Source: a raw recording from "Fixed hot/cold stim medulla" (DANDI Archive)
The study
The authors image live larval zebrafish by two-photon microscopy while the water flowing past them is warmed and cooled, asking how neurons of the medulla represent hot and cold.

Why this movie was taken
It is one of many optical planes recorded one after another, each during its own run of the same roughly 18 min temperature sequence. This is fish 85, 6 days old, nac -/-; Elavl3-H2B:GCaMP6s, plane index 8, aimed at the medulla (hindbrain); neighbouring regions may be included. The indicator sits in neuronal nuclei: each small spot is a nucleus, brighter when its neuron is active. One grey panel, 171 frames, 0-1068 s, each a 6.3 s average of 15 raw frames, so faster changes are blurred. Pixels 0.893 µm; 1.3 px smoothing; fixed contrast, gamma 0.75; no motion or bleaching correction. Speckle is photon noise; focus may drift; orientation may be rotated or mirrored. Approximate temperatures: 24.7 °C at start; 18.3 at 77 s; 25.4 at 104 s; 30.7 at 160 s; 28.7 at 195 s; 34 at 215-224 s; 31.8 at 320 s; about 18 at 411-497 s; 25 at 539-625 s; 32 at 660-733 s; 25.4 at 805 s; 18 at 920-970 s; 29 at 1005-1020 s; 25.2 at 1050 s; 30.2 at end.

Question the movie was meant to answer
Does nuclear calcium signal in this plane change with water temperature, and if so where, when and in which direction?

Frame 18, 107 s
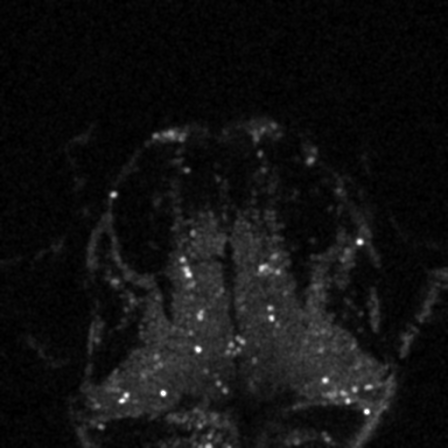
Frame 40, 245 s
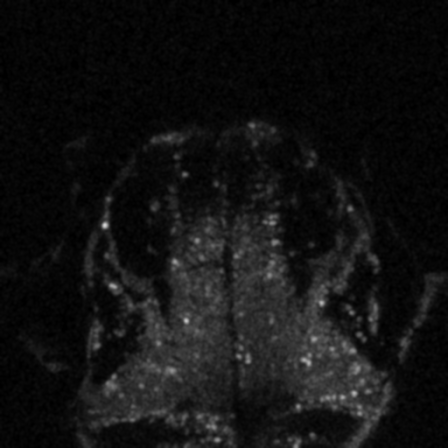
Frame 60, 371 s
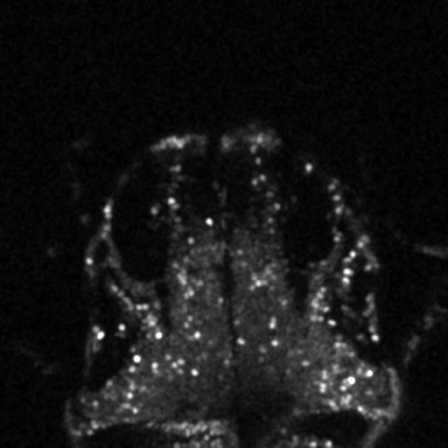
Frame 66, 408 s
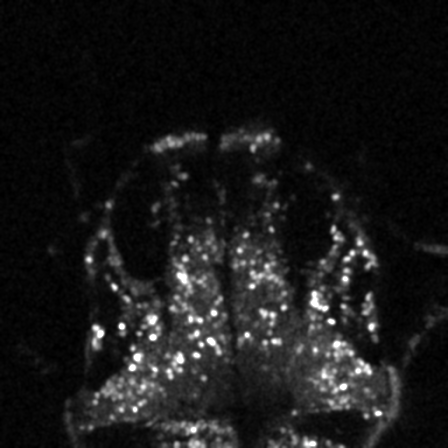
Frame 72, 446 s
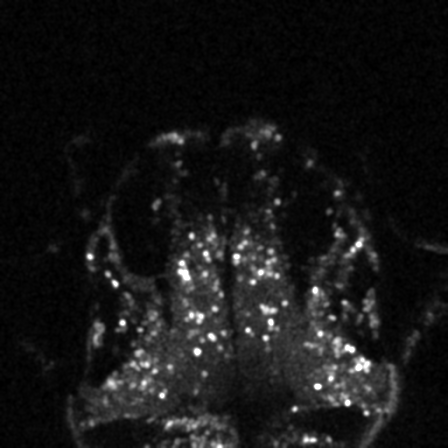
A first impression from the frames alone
One wing nucleus is bright after each of the three major rewarmings from about 18 °C. A nucleus at essentially the same place stands out at 107-119 s (weakly at 182 s), alone at 547 s, and again at 993-1005 s, each time while the cold-recruited wing around it has gone quiet. The notes treated 547 s as probably spontaneous and did not link the three. Recurrence after every cold-to-warm return suggests a warming-from-cold, reversal or cold-offset (rebound) neuron, opposite to its neighbours. Alternatively, a constantly bright nucleus re-enters the plane, because the plane also moves with temperature, and crowding hides it in the cold.

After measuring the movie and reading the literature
One hindbrain nucleus brightens when cold lifts
In one zebrafish larva, a single hindbrain nucleus is bright in all three of the rewarmings from about 18 °C and weak or silent in the two tested warmings that start from about 24-25 °C; movement of the image plane does not explain it, but whether the cell needs earlier cold or just warming through 20-25 °C cannot be told.

What cannot be tested comes first: in this protocol every warming through 20-25 °C begins in the cold, so a cell that remembers cold and a cell tuned to warming through that band look alike. There is also no motor record and no full-rate data.

Cooling to 18 °C recruits many nuclei in both wings of this hindbrain plane. As the water rewarms they fade, and one nucleus in the stronger wing stays or switches on. This was seen in 3 of 3 rewarmings, at one registered place, with the same companion spots in the two events where they can be judged. None of 170 circular shifts of its trace fits the three windows as well.

Just before the second and third rewarmings the nucleus is dark (0-8 units). It then rises from 4 through 36 to 59, and from 4 to 60 in one 6 s frame, at about 20-22 °C, and stays bright for about 40-45 s. Onset in the first event is hidden by crowding. Peaks saturate the display.

Movement of the plane is the obvious artefact. With the target masked, frames just before onset match those just after at 0.89-0.91, while the target goes from 0-4 to about 60; frames 100-102 match frame 88 at 0.85-0.86 with the target absent. The plane does change near 559 s, so the second offset is less secure. Averaging and smoothing could blur neighbours together but could not create the switch-ons.

Warming from 24 to 31 °C gives 15 or less; warming from 25 to 32.5 °C gives a weak, late 32; cooling at 867-905 s gives 0-3; the burst at 591 s leaves it dark. Several measurements go against a pure rewarming cell: flashes at 182 s and 779 s during cooling from hot, 26-61 units during cooling at 333-402 s, 13-36 early on the second cold plateau, and 33 at frame 98. Where located, the flash and cooling peaks lie 2-3 pixels aside and may be a neighbour.

By a strict test, 2 of 275 spots in this movie qualify, this one and one in the opposite wing; elsewhere 1 weak spot of 1,139 in five movies does, and none in two other fish, although the spot finder missed at least one weak candidate in fish 89. This is a finding about one nucleus, not a class.

Rebound, disinhibition and cold memory are inferences. No source paper was found. Change-sensitive fly neurons and adaptation-dependent heating responses in mouse lamina I make it a new case of a known kind. The decisive test is warming through 20-25 °C after different cold durations and starting temperatures.

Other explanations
1. CONSTANTLY BRIGHT NUCLEUS ENTERING THE PLANE: about 5%. Tissue does move several px with temperature, but matched planes show the target dark. A plane change near 559 s may sharpen the second offset, so durations are less secure than onsets.
2. DIRECTION-SELECTIVE WARMING CELL FOR ABOUT 20-25 °C, NO MEMORY: about 35%; not separable here. It stays bright to 28-29 °C in event 3, possibly slow indicator decay.
3. REFRACTORY AFTER EACH RESPONSE: possible for the 135 s ramp (about 10 s after the first response ends), unlikely for the 625 s ramp (over 60 s after); about 7%.
4. SWIMMING OR STRUGGLE: about 8%. Silent in the 591 s burst; no behaviour record.
5. SPONTANEOUS: under 5%, by the time-shift test.
6. NEIGHBOURING NUCLEI MERGED BY SMOOTHING: likely for crowded cold frames and perhaps the flashes; unlikely for the isolated event spots.
DISPLAY OR AVERAGING: a 15-frame mean, 1.3 px smoothing and fixed contrast cannot create three isolated switch-ons at one place, but they hide peak size, exact onset and close neighbours.

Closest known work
PMC10624821 (opened, passages), nearest: Drosophila second-order thermosensory projection neurons fire transiently at heating or cooling onset, tested with steps and rapid return to baseline. Same: transient response to temperature change. Different: insect, both directions, largely independent of baseline, about 1 °C/s; ours is slow, in a fish, and weak for warming from 24-25 °C.
PMC8374708 (opened, passages): mouse lamina I projection neurons; heating responses depend on adaptation temperature and cooling responses collapse when temperature rises. Same: history dependence. Different: mouse, noxious heat, and the opposite sense (warmer baseline gives larger responses).
PMC4843090 (abstract only): review of insect warming- and cooling-excited pathways.
Left as new: a candidate rewarming response in a fish hindbrain, from one nucleus.

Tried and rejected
Single-template registration failed in the cold (correlation 0.2-0.3) and was replaced by smoothed-path and tile registration. Focus drift as the full explanation was rejected by masked plane matching. A looser screen gave 9 triple sites in this plane against 0.18 under spatial shuffling, but shifting all windows in time gave up to 17, and similar or larger counts in other movies, so there is no population claim. The strict test gave 2 of 275 here and 1 of 1,139 spots elsewhere. Fish 85 plane 13 site (430,174) fails because it is also bright late in the cold (25-53). An exact mirror pair was rejected.

